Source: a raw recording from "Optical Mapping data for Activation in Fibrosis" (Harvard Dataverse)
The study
Electrical activation was optically mapped in paced, isolated, perfused atria from 7 animals (3 control, 4 with a history of persistent atrial fibrillation), each paced from four sites. This is one recording of that collection, not selected for what it shows.

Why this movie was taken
Goat G19004, left atrial roof (epicardium), after at least 6 months of induced persistent AF; any arrhythmia was shocked away before pacing. Voltage dye di-4-ANEPPS; blebbistatin suppresses contraction. Pacing is from the 'right' electrode (pulmonary-vein side; may not match screen right): S1 every 500-600 ms, then one premature S2. Stimulus instants are not given. Authors' analysis windows from movie start: last S1 beat 0-218 ms, S2 beat 268-418 ms (listed coupling 180 ms, unverified). Left: raw fluorescence. Right: same field, -dF/F against the first 40 ms, brighter = depolarised, black -0.4%, white 3.9%, lightly smoothed. Dim areas are noisy; drift and motion are uncorrected. Field 17 x 17 mm; 500 frames, 1.98 ms each (6 camera frames averaged), covering 3.982-4.972 s of an 8 s recording.

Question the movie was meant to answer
When, where and in what pattern does the atrial surface depolarise and recover around the regular and premature beats, and what follows?

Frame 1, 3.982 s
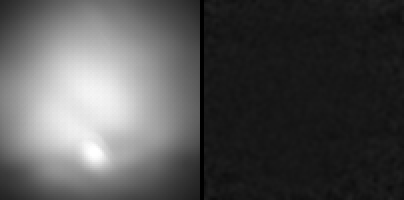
The left atrial roof is a sheet of electrically coupled myocytes, in which an action potential passes from cell to cell: sodium current drives the upstroke, gap junctions carry current to the next cells, calcium current sustains the plateau, and potassium currents restore the resting potential. Until enough sodium channels recover, the tissue is refractory. Work on other atria shows that months of AF typically shorten the action potential, largely through reduced L-type calcium current and increased inward-rectifier current, while fibrosis can separate muscle bundles and make conduction slow or indirect. The experiment probes both: a regular S1 beat shows how well-recovered tissue conducts, and an early S2 tests whether tissue that has only just recovered conducts more slowly, blocks or re-enters.

At present the sheet is most likely in diastole, repolarised and excitable, awaiting the last S1 wave. The di-4-ANEPPS signal is near zero everywhere, with no front or depolarised patch, only fine noise that is coarser toward the dimly lit margins. Because this frame belongs to its own 40 ms reference, flatness alone cannot prove rest; a sharp upstroke from this level would support it. The uneven raw fluorescence reflects dye, illumination and surface relief rather than voltage differences.

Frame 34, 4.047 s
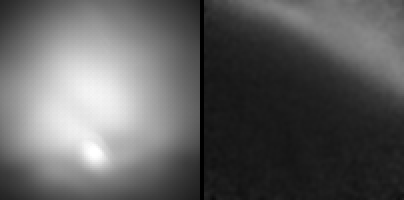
The last S1 wave is probably now entering the mapped roof, since it falls within the authors' S1 window. Myocytes in one corner depolarise while those across the rest of the sheet stay at baseline, which supports the earlier reading of diastole. A faint oblique band of depolarisation at 4.026 s strengthens by 4.038 s, and by 4.047 s it is a broad, nearly straight front spanning two margins, suggesting that the wave started outside the field.

The front advances slowly: its edge moves only about 1 mm in the last 10 ms, roughly 0.1 m/s, while the cells behind it keep depolarising. Healthy atrium usually conducts several times faster. Transverse conduction, fibrosis or reduced coupling could each cause this delay, but the frames cannot separate them. The gradual rise may partly reflect dye signal averaged over depth, with deeper layers firing at other times. The weaker corner signal is in dim, noisy tissue and cannot be read as early recovery.

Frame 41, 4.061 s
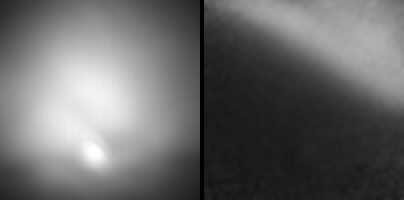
The S1 wave is still crawling into the roof, and the myocytes behind it are still depolarising. The front stays straight and continuous, and its edge gains only about 1 mm in 14 ms, a little more toward one margin. That is below 0.1 m/s, at or under the earlier estimate. Because the signal behind the edge also climbs throughout, part of this apparent advance may be growing amplitude rather than newly excited cells.

An atrial myocyte's sodium-driven upstroke normally takes only a few milliseconds, so this prolonged rise is probably a sum: bundles or layers within each pixel firing at different times, with scattered light blurring the edge. Weak sodium current or poor coupling could also slow the wave, and a front following a poorly coupled bundle boundary would look similar. The cells ahead remain near rest, with no separate breakthrough. No repolarisation is evident behind the front, so this is neither block nor recovery yet.

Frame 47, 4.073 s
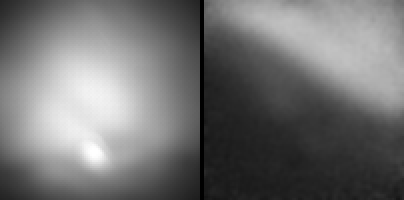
The S1 wave is close to stalling along its oblique border, while myocytes beyond that border begin to depolarise. The edge gains only about half a millimetre in 12 ms, roughly 0.05 m/s, while the signal behind it keeps rising. Ordinary cell-to-cell propagation is rarely so slow, so my earlier "crawling front" is better read as a line of marked delay or local block, with some apparent advance due to growing amplitude.

From about 4.069 s, a weak, diffuse depolarisation strengthens up to about 3-4 mm ahead of the edge, in well-lit tissue where noise is low. It is far fainter than the signal behind the border and grows steadily. Probably current is reaching these cells through deeper bundles or a few surviving bridges, so only part of the depth sampled has fired. Electrotonic spread alone would be expected to fade within a millimetre or so; scattered light or motion could still contribute. A sharp local upstroke next would favour breakthrough.

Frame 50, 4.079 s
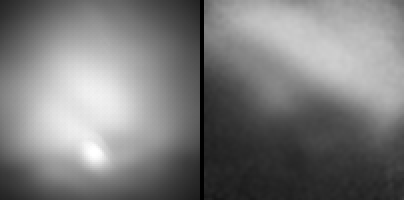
The myocytes beyond the line of delay are now being excited in earnest. In about 6 ms the weak depolarisation ahead of the border roughly doubles and becomes a broad tongue, reaching over half the signal behind it. The signal behind the border climbs only slightly, so scattered light from there cannot explain the rise, and motion is unlikely to be this quick and local.

The tongue brightens along its length almost together, including a slightly stronger tip 3-4 mm ahead near the middle of the roof, with a less depolarised strip between tip and border. A wave crossing the border at its earlier pace would not do this. Probably a bundle running beneath or along the border fired first and is now exciting the overlying layer, which favours the breakthrough reading. Fast conduction along fibres from the field margin is an alternative.

Toward the opposite margin the original front also gains about 1 mm. Cells farther ahead remain near rest, and none has clearly repolarised.

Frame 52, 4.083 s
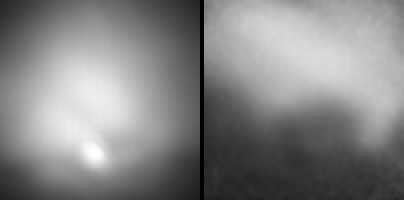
The myocytes beyond the line of delay have now fired. In about 4 ms the tongue rises from roughly half to more than four-fifths of the signal behind the border, the sharp local upstroke expected if active excitation had replaced passive spread. The strip between tongue and border fills in over the same interval, so that tissue is viable and was activated late rather than being inert scar. Here the border was a delay, not lasting block.

The tongue's outer edge barely moves while its interior brightens almost together, which still suits excitation from a deeper or adjoining bundle. Toward the opposite margin a narrow finger, about 1.5 mm long, appears ahead of the original front. Its cells rise in step with the tongue and reach their steepest upstroke at about the same moment, near 4.08 s, so a second local breakthrough is at least as likely as a front that has suddenly sped up along fibres.

Between tongue and finger, myocytes form a bay that is only weakly depolarised. They are probably partly excited at depth and will be approached from both sides. The far roof remains near rest, and no recovery is evident.

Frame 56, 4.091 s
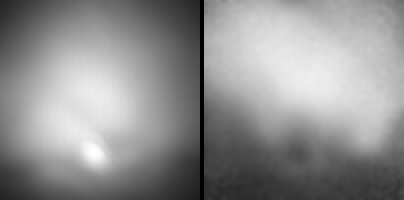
The S1 wave is now closing the bay between tongue and finger, so those myocytes were excitable and simply late. The bay's inner edge advances about 2 mm in 8 ms, roughly 0.25 m/s, while its floor brightens as a whole. That mix suits a front arriving from the border and sides into tissue already partly excited at depth. The strongest depolarisation now lies in the late-activated tissue just beyond the old line of delay, further evidence that it is not scar.

The finger brightens and widens, but its tip gains only about half a millimetre, so its cells are completing an upstroke in place rather than feeding a fast outward wave.

A small, weakly depolarised island remains ahead of the bay, exactly where raw fluorescence is brightest. Excess voltage-insensitive fluorescence would shrink the fractional signal, so late activation or block cannot be inferred there. Around it, a faint rise spreads into the far roof, probably early excitation at depth. No recovery is evident.

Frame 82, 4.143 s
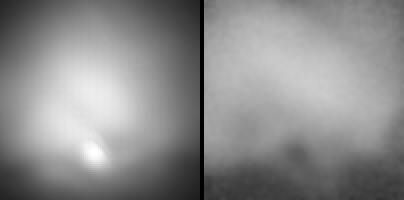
The S1 wave finishes activating the well-lit roof by about 4.11 s, and its myocytes then enter plateau and early repolarisation. The last large resting area, beside the tongue, fires between 4.091 and 4.109 s. Depolarisation extends about 4-5 mm along the margin, roughly 0.25 m/s, while the tongue's flank also spreads, leaving a fainter strip between them where the two fronts probably merged. That strip stays slightly weaker afterward, so lower signal amplitude may contribute.

Recovery then starts in the order of excitation. By 4.143 s the entry side has lost about a quarter of its peak, the late-activated band about a sixth and the flank beyond it only about a tenth. The decline is smooth, as expected when potassium currents gradually outweigh waning calcium current. The band remains strongest because its peak was highest.

The island reaches only about 1.4%, but its upstroke comes with that of its neighbours, so it is excited on time and the weakness is probably optical. The dim far strip also gives a small upstroke, peaking near 1% at about 4.12 s. It is therefore probably activated by S1 but poorly sampled, although scattered light could supply part of the signal.

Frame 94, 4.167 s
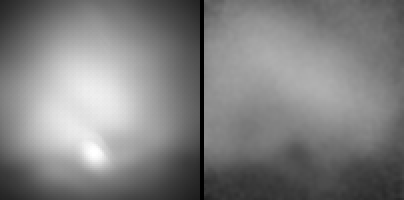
The mapped roof is still repolarising as one electrically coupled sheet, with potassium currents probably now outweighing the remaining calcium current. The late-activated band loses about a sixth of its signal in 24 ms, steadily and without an upstroke, so no new wave has entered. It remains well above baseline about 85 ms after it fired.

The decline is not equally deep everywhere. Myocytes in the corner where S1 entered lose about a quarter, as expected if the first cells to fire recover first, although that tissue is dim and noisy. The flank on the other side of the band loses a sixth to a fifth, much like the band. It looks darker mainly because its peak was lower, so activation order explains most of the pattern so far without needing shorter action potentials there.

The far strip falls by about a quarter from its small peak, as a weak repolarising signal would. The island declines with its surroundings. The authors' S2 window opens about 80 ms from now, so how far the band recovers by then will matter.

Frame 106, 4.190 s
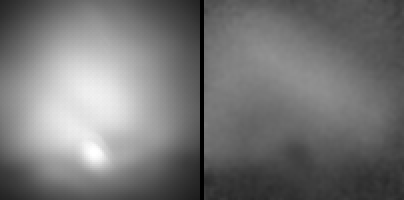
The roof keeps repolarising, and its recovery is becoming organised around the old line of delay. Myocytes on the entry side lose roughly 30% of their remaining signal in 24 ms, while the late-activated band loses about a fifth, so recovered tissue encroaches on the band's entry-side flank and leaves a narrower oblique ridge. Cells that fired first would be expected to lead recovery in this way. The opposite flank, which fired as late as the band or slightly later, also loses about a fifth. Its recovery runs in parallel, so the ridge on that side reflects signal amplitude rather than a difference in recovery.

About 105 ms after firing, the band still holds perhaps 2% fractional signal, well above baseline, so many of its cells may still be refractory. Fluorescence cannot show sodium-channel availability directly. If the lag behind the entry side persists until the S2 window opens, about 60 ms from now, a premature wave from the same side would meet less-recovered cells just where S1 was delayed. No upstroke appears yet. The far strip's small signal declines too, by about a fifth.

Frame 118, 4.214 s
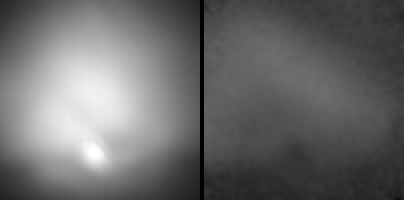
The late-activated band has moved into faster repolarisation, about 130 ms after it fired. Its signal falls by roughly 30% in 24 ms, from about 2% to 1.4%, compared with about a sixth and then a fifth over the two preceding intervals. This is the expected late phase of an atrial action potential: calcium current has largely shut off, and delayed- and inward-rectifier potassium currents probably dominate.

The entry side falls faster, by nearly 40%, and the flank beyond the band by just over a quarter. Recovery therefore still follows the order of excitation, with the entry side ahead by about 25-30 ms and the band and flank close together. The ridge fades in place and its absolute contrast shrinks. With about 36 ms until the S2 window opens, the voltage difference S2 meets at the line should be modest, although sodium channels can recover later than voltage.

No upstroke appears, including at the S1 entry corner. The far strip continues its small decline along with the rest of the sheet.

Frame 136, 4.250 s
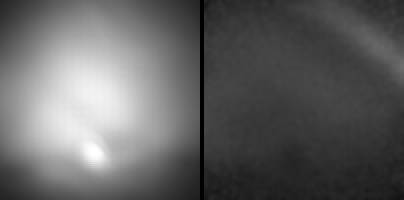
The S2 wave is probably now entering the roof from the same corner as S1, so those myocytes have recovered enough to fire again. Depolarisation is faint at 4.238 s, clear by 4.244 s, and by 4.250 s a straight oblique band parallel to the S1 front. It appears about 212 ms after S1 first showed there. If the listed 180 ms coupling is right, S2 took some 30 ms longer to arrive, as delayed capture or slower conduction in incompletely recovered tissue could cause.

Its inward edge moves only 0.5-1 mm in the last 6 ms, roughly 0.1-0.15 m/s, while its amplitude grows. S1 was similarly slow here, so the delay cannot be blamed on prematurity alone. The darker corner behind is dim and noisy, so it need not be recovery.

Ahead, the late-activated ridge has nearly faded, to perhaps 0.8%, further weakening the idea of a strong voltage gradient; sodium-channel recovery remains unseen.

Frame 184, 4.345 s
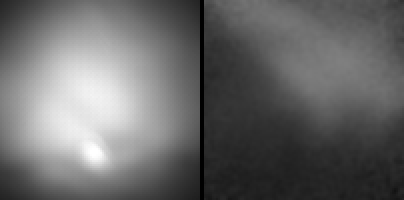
The S2 wave nearly stalls at the same line that delayed S1, then excites the cells beyond it. After crossing the entry side at roughly 0.1 m/s, its edge gains only about 1 mm between 4.282 and 4.329 s, or some 0.02 m/s. That is too slow for ordinary propagation, so this is probably near-block.

Meanwhile a weak rise of only about 0.2% appears near 4.303 s beyond the line, where S1's tongue had emerged, about 65 ms after S2 entered against some 55 ms for S1. It holds without growing into a full upstroke. Probably the early route that S1 used, perhaps a deeper bundle, carried S2 too but excited only part of the depth.

By 4.345 s a strong breakthrough reaches about 3 mm past the line from a different place, nearer the middle of the line, about 105 ms after entry. With the early route failing, these cells apparently had to wait for slow passage across the line. Incomplete sodium-channel recovery in a junction already short of driving current could explain both effects.

The entry side fades from about 4.313 s. Earlier repolarisation there could permit re-entry, but no returning wave is visible. The far roof remains unexcited.

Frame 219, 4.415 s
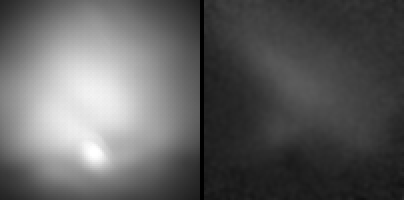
The premature wave completes its breakthrough, and its depolarisation then fades as the sheet repolarises. The strong upstroke spreads both ways along the band within several milliseconds, so S2 was delayed at the line rather than blocked. A separate patch lights up toward the opposite margin at about 4.35 s, where S1's finger had fired, and joins the main depolarised area within about 12 ms. The repeat of site suggests a fixed second breakthrough from deeper tissue. From about 4.372 s a weak branch extends some 3 mm past the side of the low-signal island, then fades in place.

The flank beyond the band, which S1 excited fully, shows no full upstroke after its earlier slight rise; its margin stays flat. Probably its cells were still refractory or received too little current, giving regional block, perhaps with weak activation at depth.

The band's signal peaks near 2% and roughly halves in 58 ms, whereas S1 lost only about a quarter in similar time. A shortened premature action potential fits. The entry side recovers first, which leaves it potentially excitable, and no wave has returned so far.

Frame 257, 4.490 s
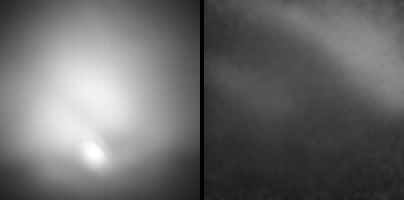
The conduction system is no longer quiet after S2: a third wave enters the roof from the same corner as S1 and S2. Those entry-side myocytes depolarise faintly at 4.426 s and clearly by 4.440 s, about 190 ms after S2 appeared there. That is too early for a resumed 500-600 ms S1 train. Re-entry through a path outside the field is plausible, but a triggered beat or unlisted stimulus could look the same.

The wave again loses speed at the line of delay. Its edge gains roughly 1-1.5 mm between 4.440 and 4.464 s, then only about half a millimetre in the next 26 ms.

At 4.490 s, a separate patch about 7 mm long emerges on the flank that S2 failed to excite fully, with less depolarised tissue between it and the front. It starts near 4.48 s at its inner end, where S1's tongue and S2's weak rise also appeared, and at a similar delay of about 60 ms after entry. The same early route therefore probably fires again, now into cells that have rested since S1. The upstroke is still under way, and no circuit can be seen.

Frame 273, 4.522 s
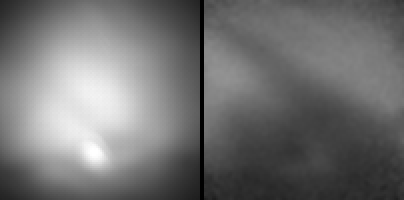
The flank that S2 failed to excite now becomes active, confirming that its cells were viable. The margin-side part of the patch more than doubles its signal in 32 ms and by 4.522 s matches or exceeds the entry-side wave. The inner end led by about 8 ms but gains little more, so activation there probably stays partial or deep, in cells that S2 excited about 140 ms before. Excitation therefore ran from the inner end out to the margin, roughly 6 mm in 8 ms or about 0.7 m/s, and then along the margin. Breakthrough from a deeper bundle fits this order better than a wave arriving from outside the field.

On the entry side, the front creeps only about 1 mm while the cells behind it begin repolarising. An oblique strip between the two active regions brightens but stays less depolarised. S2 excited tissue near there about 165 ms ago, so refractoriness may add to the fixed conduction delay. A faint rise beside the low-signal island peaks near 4.506 s and subsides, possibly activity at depth. No closed re-entrant path is visible.

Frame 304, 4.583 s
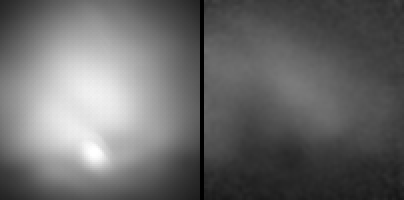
The third wave gets past the line of delay, chiefly by a route near the margin opposite the newly active flank. There the front pushes about 3 mm farther between 4.522 and 4.541 s, roughly 0.15 m/s, while its middle barely moves. By 4.553 s, myocytes in the roof's interior depolarise from that side, faster than the front could have crept directly across the line. The wave probably bypassed the slow segment, though excitation from depth remains possible.

Meanwhile, flank activity extends along its own margin, and by 4.563 s the strip between the two active regions fills in. The fronts probably merge there, which would extinguish both along the seam. A central bay stays low until about 4.573 s, then rises only weakly, perhaps because its cells are partly refractory or activated only in part of their depth.

The entry corner repolarises first, leaving a fading oblique ridge over the late tissue. That corner may again be excitable, but no fourth wave appears.

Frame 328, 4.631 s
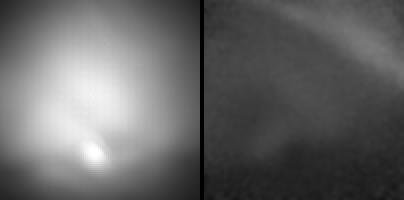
A fourth wave is entering the roof from the same corner, so the electrical activity after S2 is now repetitive. The entry-side myocytes, near their resting level at 4.599 s, depolarise faintly at 4.607 s and form a clear oblique band by 4.623 s. This is roughly 180 ms after the third wave first appeared, against about 190 ms for the wave before it. That near-regular rhythm suits re-entry around a path largely outside the field, but focal firing or unlisted pacing could produce it too; the interval is uncomfortably close to the listed 180 ms coupling.

The front again moves slowly, about 1-1.5 mm in 16 ms, or nearly 0.1 m/s. Ahead of it, the oblique ridge over the late tissue has almost faded, so most cells there have nearly repolarised, although sodium-channel recovery may lag. A weak branch develops beside the low-signal island and outlasts its surroundings, much as after S2, suggesting the third wave took the same late path before dying out.

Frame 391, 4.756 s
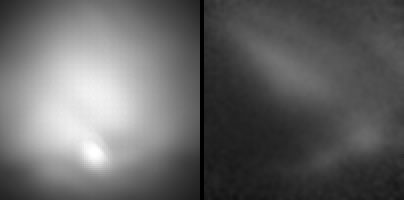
The fourth wave repeats the near-stall at the fixed line, then gets past it at two places. The front gains only about 1.5 mm between 4.653 and 4.692 s, roughly 0.04 m/s, while the entry corner repolarises behind it. This time nothing rises on the flank at the early delay of about 60 ms, so the early route that served S1 and the third wave appears to fail completely. The tongue beyond the line appears by 4.736 s and strengthens by 4.756 s, about 125-150 ms after entry and later than S2's breakthrough. That supports a fixed weak junction, further slowed by short recovery.

From about 4.726 s, a separate round patch about 3 mm wide fires near the margin, where S1's finger, S2's second breakthrough and the third wave's bypass also appeared, with less depolarised cells between it and the front. This repeat suits a fixed breakthrough from a deeper bundle. It then sends a branch about 4 mm toward the low-signal island in 20 ms, roughly 0.2 m/s.

The flank beyond the tongue is still quiet at 4.756 s. A faint rise at the entry-side margin from about 4.736 s may be the start of a fifth wave, but is too small to be sure.

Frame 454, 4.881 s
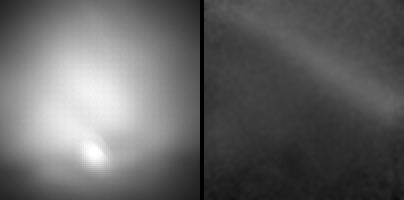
The fourth wave fully breaks through, and a fifth enters the roof from the same corner. By 4.776 s the tongue has pushed about 3-4 mm beyond the line toward the low-signal island, roughly 0.2 m/s. Depolarisation then spreads from the tongue across the flank, reaching its margin near 4.788 s. The fourth wave, unlike S2, therefore reached this flank, some 300 ms after the third wave fired it, but late and across the surface rather than by the early route. The second breakthrough patch fades meanwhile, and by 4.881 s most of the late tissue has nearly repolarised.

The faint entry-side rise was probably the fifth wave's start. It came in two steps: a small one at the margin near 4.736 s and a clearer upstroke near 4.78 s, as if a deeper or neighbouring layer fired first. Its steepest rise falls about 160 ms after the fourth's, against about 180 ms for the preceding interval. The front then gains only about 3 mm in 84 ms, roughly 0.035 m/s, and the cells behind recover, leaving a narrow ridge near the fixed line. No breakthrough is visible yet, so delay and block cannot be separated. Repeated entry keeps re-entry outside the field plausible, but does not prove it.

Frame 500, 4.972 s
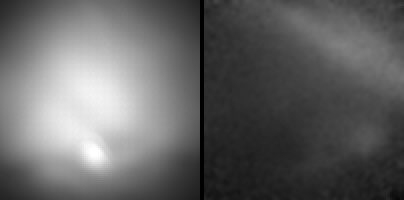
The fifth wave gets past the fixed line only weakly, and a sixth wave enters from the same corner. A patch of myocytes a few millimetres beyond the fading ridge depolarises faintly at 4.897 s and clearly by 4.910 s, in the part of the interior that the third wave reached first after its bypass, so the fifth wave was not wholly blocked. Its signal stays far below S1's breakthrough. Probably only part of the depth fires, or cells excited by the fourth wave about 130 ms earlier are still partly refractory. The activity then weakens, and a separate small upstroke follows at about 4.942 s at the fixed breakthrough site near the adjacent margin, which again sends a faint branch toward the low-signal island. The opposite flank shows no clear upstroke.

The sixth wave is a clear band by 4.926 s. Its steepest rise comes about 160 ms after the fifth's, so entry intervals have shortened from about 190 ms but the last two are roughly equal. It advances roughly 2 mm in 30 ms, then slows while the corner recovers behind it. The recording ends with arrhythmic activity continuing; re-entry outside the field fits, but rapid focal firing remains possible.

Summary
The atrial roof works as layered, electrically coupled muscle: sodium current and gap junctions carry each wave, and potassium currents restore rest. After near-baseline signal at 3.982 s, the S1 wave entered from one corner at about 4.03 s and nearly stalled at an oblique line. By 4.083 s the cells beyond had fired, almost together over several millimetres, probably from a deeper or adjoining bundle. Most of the well-lit roof was activated by about 4.11 s. It then recovered largely in the order it was excited: the entry side reached half-repolarisation about 25-30 ms before the late band and flank.

S2 entered at about 4.24 s. The early route beyond the line gave only a weak rise near 4.303 s, and the strong breakthrough came elsewhere at about 4.345 s, some 105 ms after entry. One flank was left without a full upstroke. Four more waves then appeared at the same corner, near 4.42, 4.60, 4.74-4.78 and 4.91 s. They slowed again at or before the line, and the fifth broke through only weakly. Activity was continuing at 4.972 s.

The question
The movie answers this partly. It shows clearly where S1 appears, slows and breaks through (4.047-4.091 s), that S2 slows at the same line and crosses it late with regional failure (4.250-4.415 s), and that repeated activity follows (4.440-4.972 s). S1 needs about 57 ms to cover most of this field, against 12-22 ms in two control roofs of this collection. Action potential durations are uncertain because of drift, possible motion and mixed depths.

Without stimulus instants, wave identities rest on the authors' windows. No frame shows a complete circuit, so re-entry outside the field, focal firing and unlisted stimulation remain possible. Repeated activity after S2 also occurs in one of those controls, so it is not specific to AF history. The dim far strip and bright-fluorescence island give small, well-timed S1 upstrokes and are probably viable but poorly sampled.

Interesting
First, waves repeatedly slow at one line and get past it at recurring sites, notably one near the margin that fires with S1 and with S2 and later waves. A structural weak junction bridged by a few deeper bundles could explain this. In goats, long AF concentrates fibrosis in the outer millimetre of the wall and impairs transverse conduction there (PMC7047215). I am confident of the line, moderately of the cause. Pacing across a range of intervals and from both sides, then three-dimensional histology, would test it.

Second, the flank seems to be fed by an early route that acts about 55-65 ms after entry: fully with S1, weakly with S2, fully with the third wave (4.48-4.52 s), and not with the fourth, which reaches the flank only late, by spread from the tongue (4.760-4.788 s). A bundle that needs longer to recover than the entry side is a likely cause; confidence is moderate. Simultaneous endocardial-epicardial mapping could test it.

Third, entry intervals shorten from about 190 ms to about 160 ms, where the last two agree. The source may be settling at a faster rate that this region follows only in part. Confidence is moderate for the shortening, which covers few beats with a two-step fifth onset, and low for mechanism. Wider mapping with the stimulus log, followed by ablation of a candidate pathway, would test re-entry against focal firing.

